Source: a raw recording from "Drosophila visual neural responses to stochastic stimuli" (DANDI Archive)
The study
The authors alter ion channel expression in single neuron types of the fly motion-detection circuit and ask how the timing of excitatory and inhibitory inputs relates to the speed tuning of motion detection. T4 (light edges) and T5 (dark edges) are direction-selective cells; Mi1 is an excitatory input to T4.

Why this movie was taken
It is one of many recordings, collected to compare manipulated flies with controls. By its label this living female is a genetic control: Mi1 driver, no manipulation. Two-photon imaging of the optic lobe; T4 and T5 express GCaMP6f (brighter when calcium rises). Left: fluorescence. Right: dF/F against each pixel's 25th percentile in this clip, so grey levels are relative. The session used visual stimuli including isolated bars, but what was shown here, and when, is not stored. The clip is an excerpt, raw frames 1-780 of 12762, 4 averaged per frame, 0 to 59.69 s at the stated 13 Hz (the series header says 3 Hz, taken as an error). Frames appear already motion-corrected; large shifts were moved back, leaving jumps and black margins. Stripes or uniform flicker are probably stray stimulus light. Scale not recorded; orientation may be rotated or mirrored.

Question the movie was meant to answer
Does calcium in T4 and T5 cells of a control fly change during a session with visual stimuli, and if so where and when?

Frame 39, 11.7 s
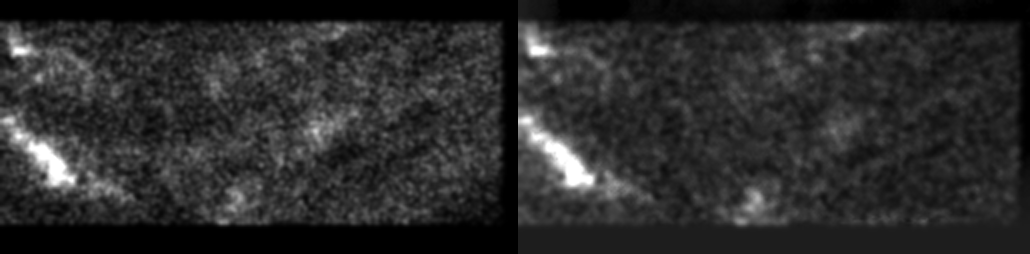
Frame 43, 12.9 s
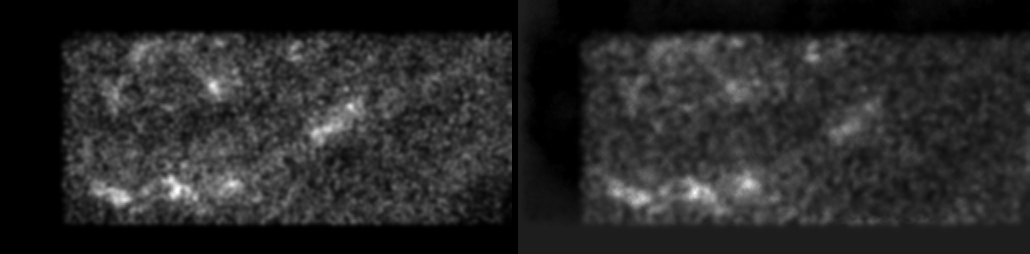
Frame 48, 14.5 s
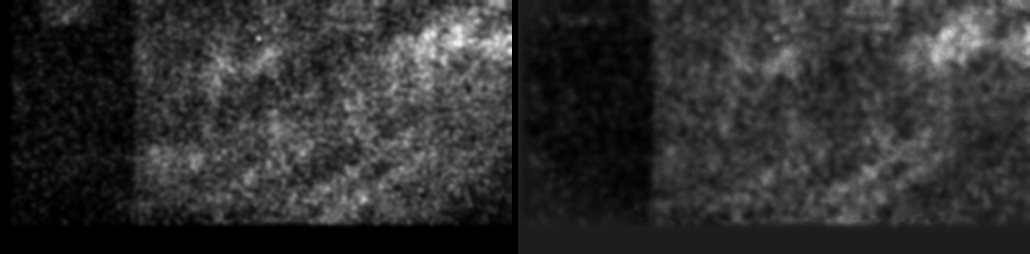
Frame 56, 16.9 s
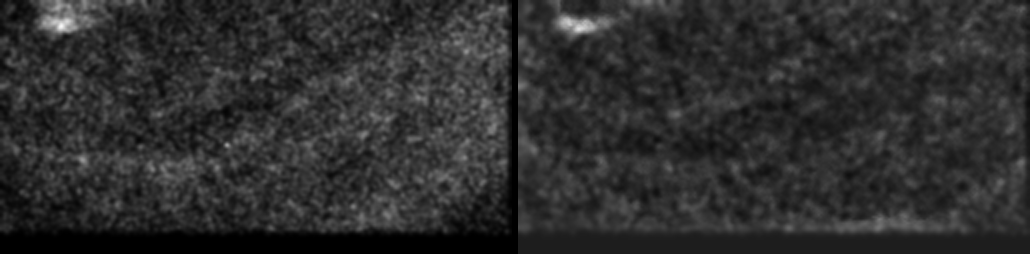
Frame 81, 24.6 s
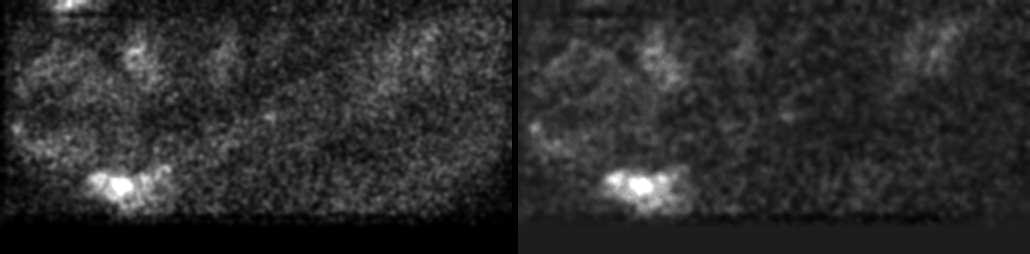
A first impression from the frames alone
Waves travelling in opposite directions use adjacent but separate strips. Seen: at 12.9 and 24.6 s the active lower-row patches lie outside the resting band, while at 34.8 to 35.4 and 47.4 to 48.3 s they lie on it. Established: T4/T5 terminals of opposite preferred direction occupy neighbouring lobula plate layers. Inference: the layers for the two directions are separated here by activity alone, and each direction uses the same strip whether the background is rising or falling, as expected if T4 and T5 share direction layers. Focus change during brain movement is the main competitor.

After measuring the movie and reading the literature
Opposite motion waves use neighbouring strips
In one living fly's motion-vision centre, two calcium waves sweeping one way ran along one thin strip of tissue and two sweeping the other way ran along the strip next to it, which fits the known layering of these cells by preferred direction.

What could not be tested comes first: there is no stimulus record, layer marker, z position or separation of T4 from T5, so the layer reading is inferred. The test of direction against polarity, run on all six movies, favours direction in the main movie and clearly in one other, but not in two.

T4 and T5 axons sort by preferred direction into lobula plate layers, light- and dark-edge cells sharing each layer (PMC5582866; PMC8769539). The first reader suggested that activity alone shows two such layers.

In this fly, 4 of 4 waves fit. Two travel away from the compact structure (r 0.89, 0.94) on an outer strip; two travel towards it (r -0.98, -1.00) on the resting band. At x 100-140 the peaks lie at y 189 and 198 against 148 and 156. The preference is graded: own strip is 2-5 times the other, and weaker activity moves the same way on the other strip. Background rises with one wave of each direction and falls with the other, so here strip follows direction rather than polarity.

Brain movement was the main rival. Unregistered frames give the same strips. Outer activity persists with the compact structure in place. The upper-row patch does not move up when the lower row does. Frames 113-114 show both strips at once, without a doubled upper patch, so averaging or restored shifts did not make two strips from one; the outer patch there comes from a stationary phase. Focus is less secure: quiet tissue matches rest at 0.48 in the first wave and 0.66-0.76 in the others, against 0.81-0.85 between rest periods.

Of five other movies sharing event times, one, nearly motionless, repeats it clearly: direction pairings 0.65 and 0.61, polarity 0.10, strips 25-27 half-size pixels apart. Two are partial: their strip peaks split by direction at columns chosen after viewing, but one correlates as well by polarity. One is marginal and one negative. The clear repeat is a slowpoke fly; neither other Mi1 control repeats it clearly.

The outer strip is also not reserved for one direction: a stationary phase lights it three times, perhaps an unresolved neighbouring layer for vertical motion (inference).

The best explanation is neighbouring direction layers of T4/T5 terminals, about 85% likely, without knowing which is front-to-back. The source paper could not be opened. Nearest opened work, PMC8769539, already maps these layers with edges, so nothing new in principle remains.

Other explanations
1. In-plane displacement or faulty restoration of shifted frames: about 4%. For: events coincide with restored shifts, and E1 lacks the compact structure. Against: E2 frames 83-85 have it in place (y 12-14, rest median 15) and peak at y 198; between E2 and E3/E4 the upper patch does not move up with the lower row (y 81-90 in E2, 90-93 in E3, 70-95 in E4); other4.
2. Focus change: about 6%. For: E1 quiet structure match 0.48; z not measured. Against: E2-E4 0.66-0.76, both strips in frames 113-114, other4 0.77-0.87.
3. Strips follow polarity (T4 against T5): about 1% for this movie, since each strip is used once with rise and once with fall; polarity does compete in other5 and other2.
4. One strip is dendrites or another neuropil: about 4%. For: no marker. Against: the four subtypes' dendrites are intermingled (established), so 2-5 fold direction preference is not expected.
5. Stray stimulus light: under 1%; patches are compact, tissue-shaped and travelling.

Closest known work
Nearest: PMC8769539 (opened passages): GCaMP6f in T4/T5 terminals, ON and OFF edges in eight directions; layers A and B average front-to-back and back-to-front, with retinotopic maps. Same: direction by layer for T4 and T5. Differs: known stimuli, single units, finer tuning. Left as new here: only a travelling-wave view in raw data of one or two flies, no new principle.
PMC5582866 (opened passages): states T4 and T5 project to layers 1-4 by preferred direction (citing Maisak et al. 2013); apparent-motion stimuli.
PMC5047565 (opened passages): terminals activated in separate sublayers for four directions of gratings.
PMC6361130, PMC5997761: abstracts only; four subtypes, one layer each.
Maisak et al. 2013 was not found to open.

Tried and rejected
A check (exhaustive registration) returned nothing, apparently a time-out; replaced by FFT registration. NCC was weak in some event frames (0.04-0.4), so profiles were repeated unregistered. Travel in other movies is mixed: other5 E2 r 0.38, other6 E2 -0.23 and E3 0.52 and 0.36, the wrong sign for E3; other2 E2 -0.67. Direction-map repeat in other5 was downgraded after the polarity control. My first use of frame 113 as a same-frame test of two opposite waves was too strong: it shows two strips coexisting, one lit by a stationary phase. Processing: frames are 4-raw averages with shifts restored by the pipeline and 1 px smoothing; averaging could blur or double patches within a frame, but the upper patch is not doubled at the strip gap, and averaging cannot pair strip with direction. The 60 s excerpt gives only two waves per direction.

